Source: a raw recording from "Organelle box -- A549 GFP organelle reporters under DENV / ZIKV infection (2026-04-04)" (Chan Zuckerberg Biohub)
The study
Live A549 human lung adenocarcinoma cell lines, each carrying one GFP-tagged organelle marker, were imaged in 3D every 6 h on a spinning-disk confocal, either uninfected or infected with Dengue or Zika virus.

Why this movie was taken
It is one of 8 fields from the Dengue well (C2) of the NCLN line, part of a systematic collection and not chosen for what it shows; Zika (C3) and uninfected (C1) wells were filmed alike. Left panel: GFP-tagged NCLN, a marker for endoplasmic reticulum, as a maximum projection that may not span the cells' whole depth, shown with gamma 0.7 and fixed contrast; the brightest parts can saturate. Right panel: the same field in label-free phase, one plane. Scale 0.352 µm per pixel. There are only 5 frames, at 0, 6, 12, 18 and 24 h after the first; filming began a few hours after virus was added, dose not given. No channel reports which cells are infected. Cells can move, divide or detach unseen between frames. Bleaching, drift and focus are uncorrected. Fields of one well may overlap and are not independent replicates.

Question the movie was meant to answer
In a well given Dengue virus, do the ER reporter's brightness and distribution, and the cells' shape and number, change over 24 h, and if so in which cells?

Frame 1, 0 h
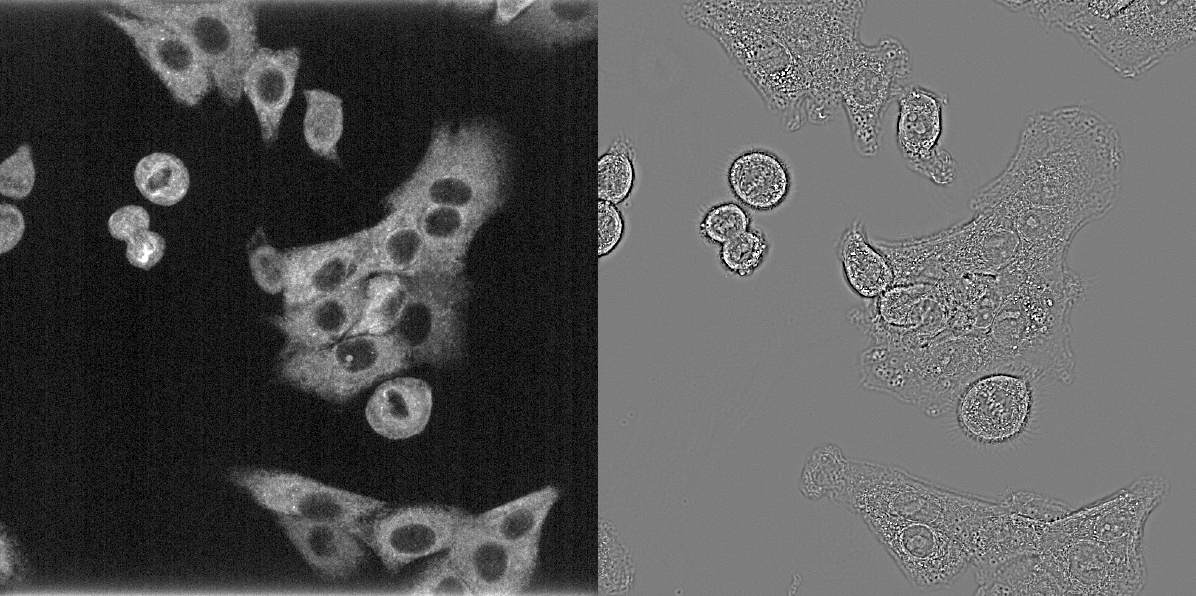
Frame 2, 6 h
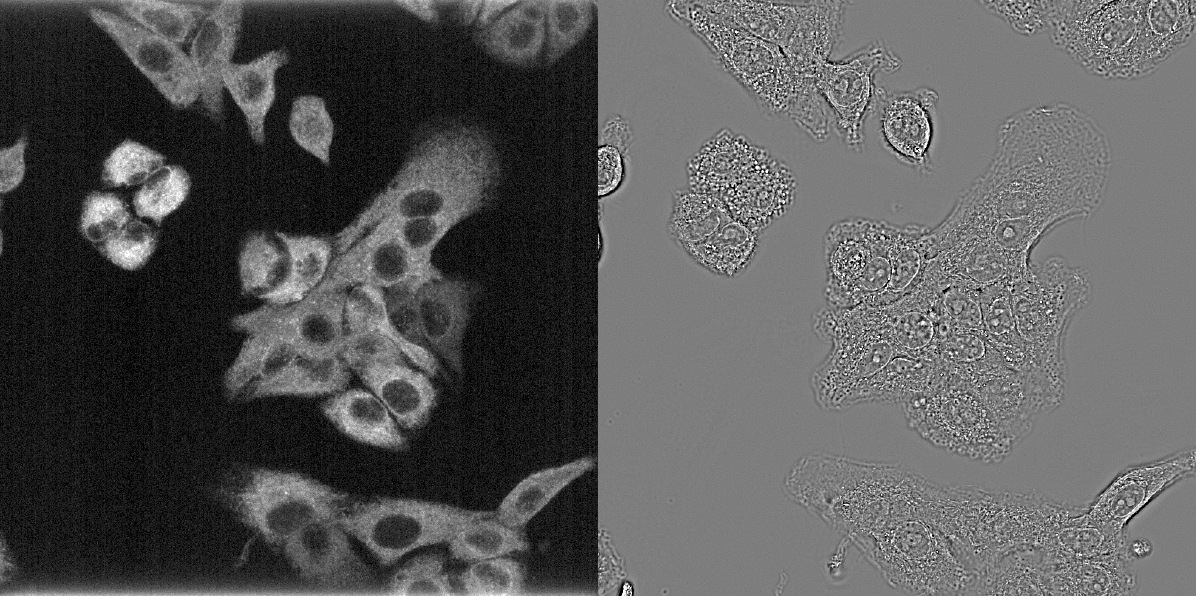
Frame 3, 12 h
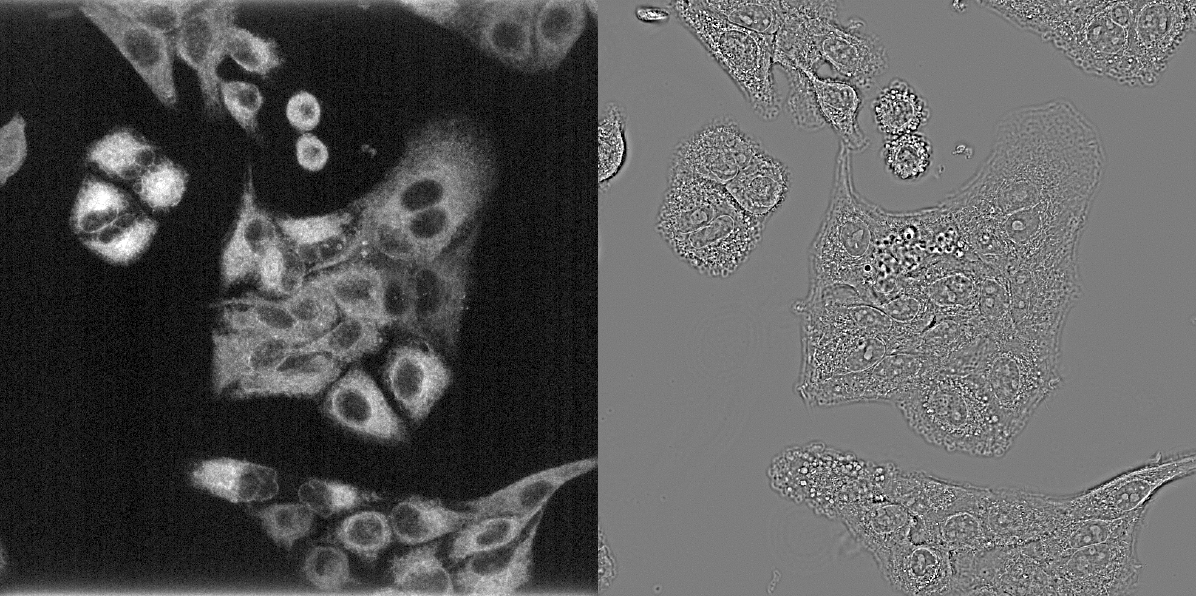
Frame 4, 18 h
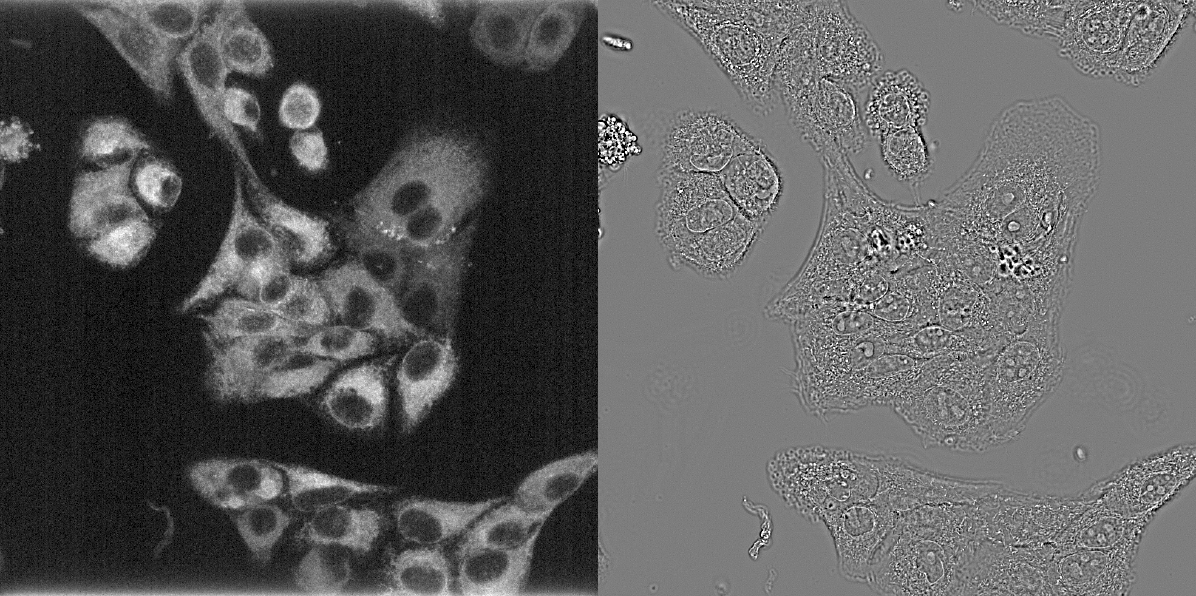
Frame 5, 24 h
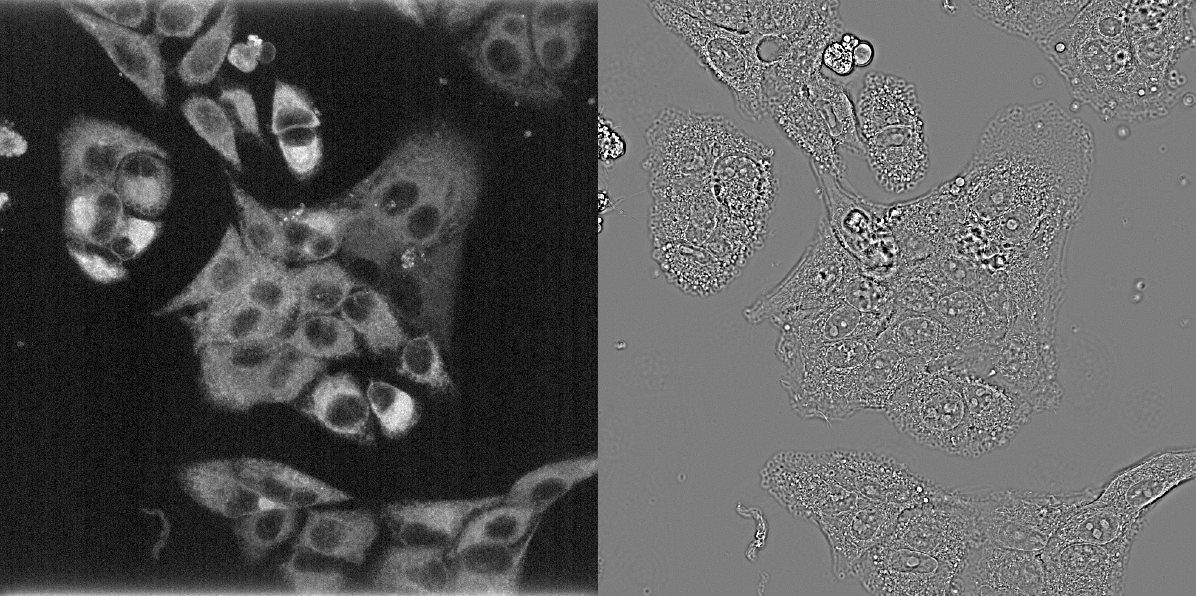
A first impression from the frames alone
Possible cell-in-cell engulfment forming inside the ER-massed cluster. Seen: at 18 h one bright round cell, its nucleus pushed to the outer edge, sits at the cluster margin, set off by an NCLN-poor gap and a curved phase boundary. By 24 h a round body with a two-lobed nucleus lies deeper, ringed by a smooth gap with thin NCLN-positive cytoplasm outside it, and appears dimmer than the round cell at 18 h. The adjacent cell that had spread its ER evenly is the natural host candidate. Known: entosis gives a round inner cell in a smooth vacuole, sometimes followed by degradation. Inference: the evenly spread ER of the neighbour may reflect stretching around its target. Overlap in the projection or a daughter squeezed between neighbours is still possible.

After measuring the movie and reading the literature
Round cell packed among neighbours; swallowing unproven
In one small cluster in a Dengue-treated well, a round cell is partly cupped by its neighbours at 18 and 24 hours, but the visible cup is open on one side and seems to be made by several cells, so these flattened images cannot show that one cell is inside another.

The test that would decide this, z-slices through the round cell, was not available, and no membrane or infection marker is shown. What follows concerns one cell, or two, in one cluster.

At 18 h a round A549 cell with massed ER and its nucleus at the outer edge sits on the east side of an isolated cluster, behind a curved NCLN-poor gap. At 24 h a round body about 19 um across with a two-lobed nucleus lies near the same place. So the first reader's description is right in outline.

The closed ring is not. A gap with a brighter rim is found in 16 of 24 sectors at 24 h and in none of the 7 facing the medium, where GFP falls straight to background. The rim appears to belong to three neighbours, not one host. Nor is closing over time established: I first measured 11 then 17 sectors, but the stricter repeat gives 14 (12-17) then 16 (14-17). The estimates lean towards closing, within error.

Several findings go against my reading. The phase arc is smooth at 24 h, a phase-dark lens lies beside it, and a granular margin has appeared on the open side, continuous with the upper cell. That margin is 7 px wide; the cluster's other free edges show 6-13.5 px, so no host is required, but a host sheet poor in NCLN is not excluded. The maximum projection could also create a false rim or fill a real gap.

The dimming is mostly shared: 29% in the body, 20% in the cluster, 9% in the rest of the field. Whether the two round cells are the same is uncertain, since signal sums and brightness suggest different histories.

Cupped round bodies were picked by eye in 3 of 5 other movies, one Dengue, one Zika, one uninfected, and score 20-24 of 24 on the same measure. They lie in crowded sheets, where neighbours are everywhere; the point is that the measure, and the look, are not specific to infection or to engulfment. No enclosed cell was proven in any.

Cell-in-cell formation in adherent human epithelial cells is published with membrane and 3D evidence (PMC5505699), and ER massing in flavivirus infection is published too. The record does not mention either being linked. I commit to ordinary packing beside neighbours at about 75%, early engulfment 15%, overlap 10%. 'Already known' means that nothing new is established: engulfment would be a known process, and packing is ordinary. Whether infection plays any part is untested.

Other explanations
1. Early or incomplete cell-in-cell engulfment with a GFP-poor host sheet on the east: about 15%. For: smooth arc, lens, new east margin. Against: open GFP side, several cells in the rim, no robust closing over 6 h, no crescent host nucleus seen (weak, since a check notes that encircled cells can lack it).
2. Overlap in the maximum projection, round cell above or below a neighbour: about 10%. It could produce the rim and the partly filled gap; only the z-stack decides.
These three readings (75, 15, 10) cover the geometry. Two further questions are separate:
3. Cell history: whether the 24 h body is the 18 h cell. A swap or wedged daughter is about 35-40%. For: four cells by eye at 18 h, five at 24 h; lower cell's bright mass 819 is near the later sum 353+436=789, fitting a division; brightness alone matches the lower-right cell to the 18 h round cell. These two clues conflict: the first would leave the round cell's identity intact. No mitosis was caught.
4. Digestion of an inner cell: under 5%. Excess dimming over the cluster is about 9 points, identity is uncertain, and nucleus and ER mass remain distinct.

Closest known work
Nearest, PMC5505699 (opened, passages): live imaging and CLEM of cell-in-cell formation in adherent human epithelial cells (Cdc42-depleted 16HBE), the inner cell entering during or shortly after mitosis; also shows partly formed structures in taxol-treated MCF7. Same: round cell against adherent neighbours. Differs: membrane and 3D proof there, none here; no mitosis of the body caught here. Left as new if engulfment were proven: a possible case in Dengue-treated A549, cause unknown.
PMC7563411 (opened, passages): entosis criteria, large vacuole and crescent outer nucleus; the latter not seen here.
PMC6695441 (opened, one passage; abstract): engulfment in each of 21 normal tissue cell lines, so a single event would not be virus-specific; encircled cells in heart tissue mostly lacked a visible crescent host nucleus.
PMC10754076 (opened, passages): Zika concentrates ER near the nucleus; nothing on engulfment in the passages read.
PMC9640912 (opened, passages): perinuclear ER signal rises during Dengue infection; no passage for 'cell-in-cell'.
No paper on Dengue-induced homotypic cell-in-cell formation appeared; title and abstract search only.

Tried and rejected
My first claim that cupping grew from 11 to 17 of 24 sectors is withdrawn: a check, with nuclear dips mostly excluded and the centre and threshold varied, gives overlapping ranges. The stricter measure still admits some false sectors at 18 h (0 and 45 degrees). An automatic whole-field detector scored the target only 13 and 11 of 24 while packed cells, uninfected included, scored 17-23; it fails its positive control and its counts are not used. Integrated intensity as an identity tag gave conflicting matches. Saturation does not explain the dimming (3 pixels at each time).

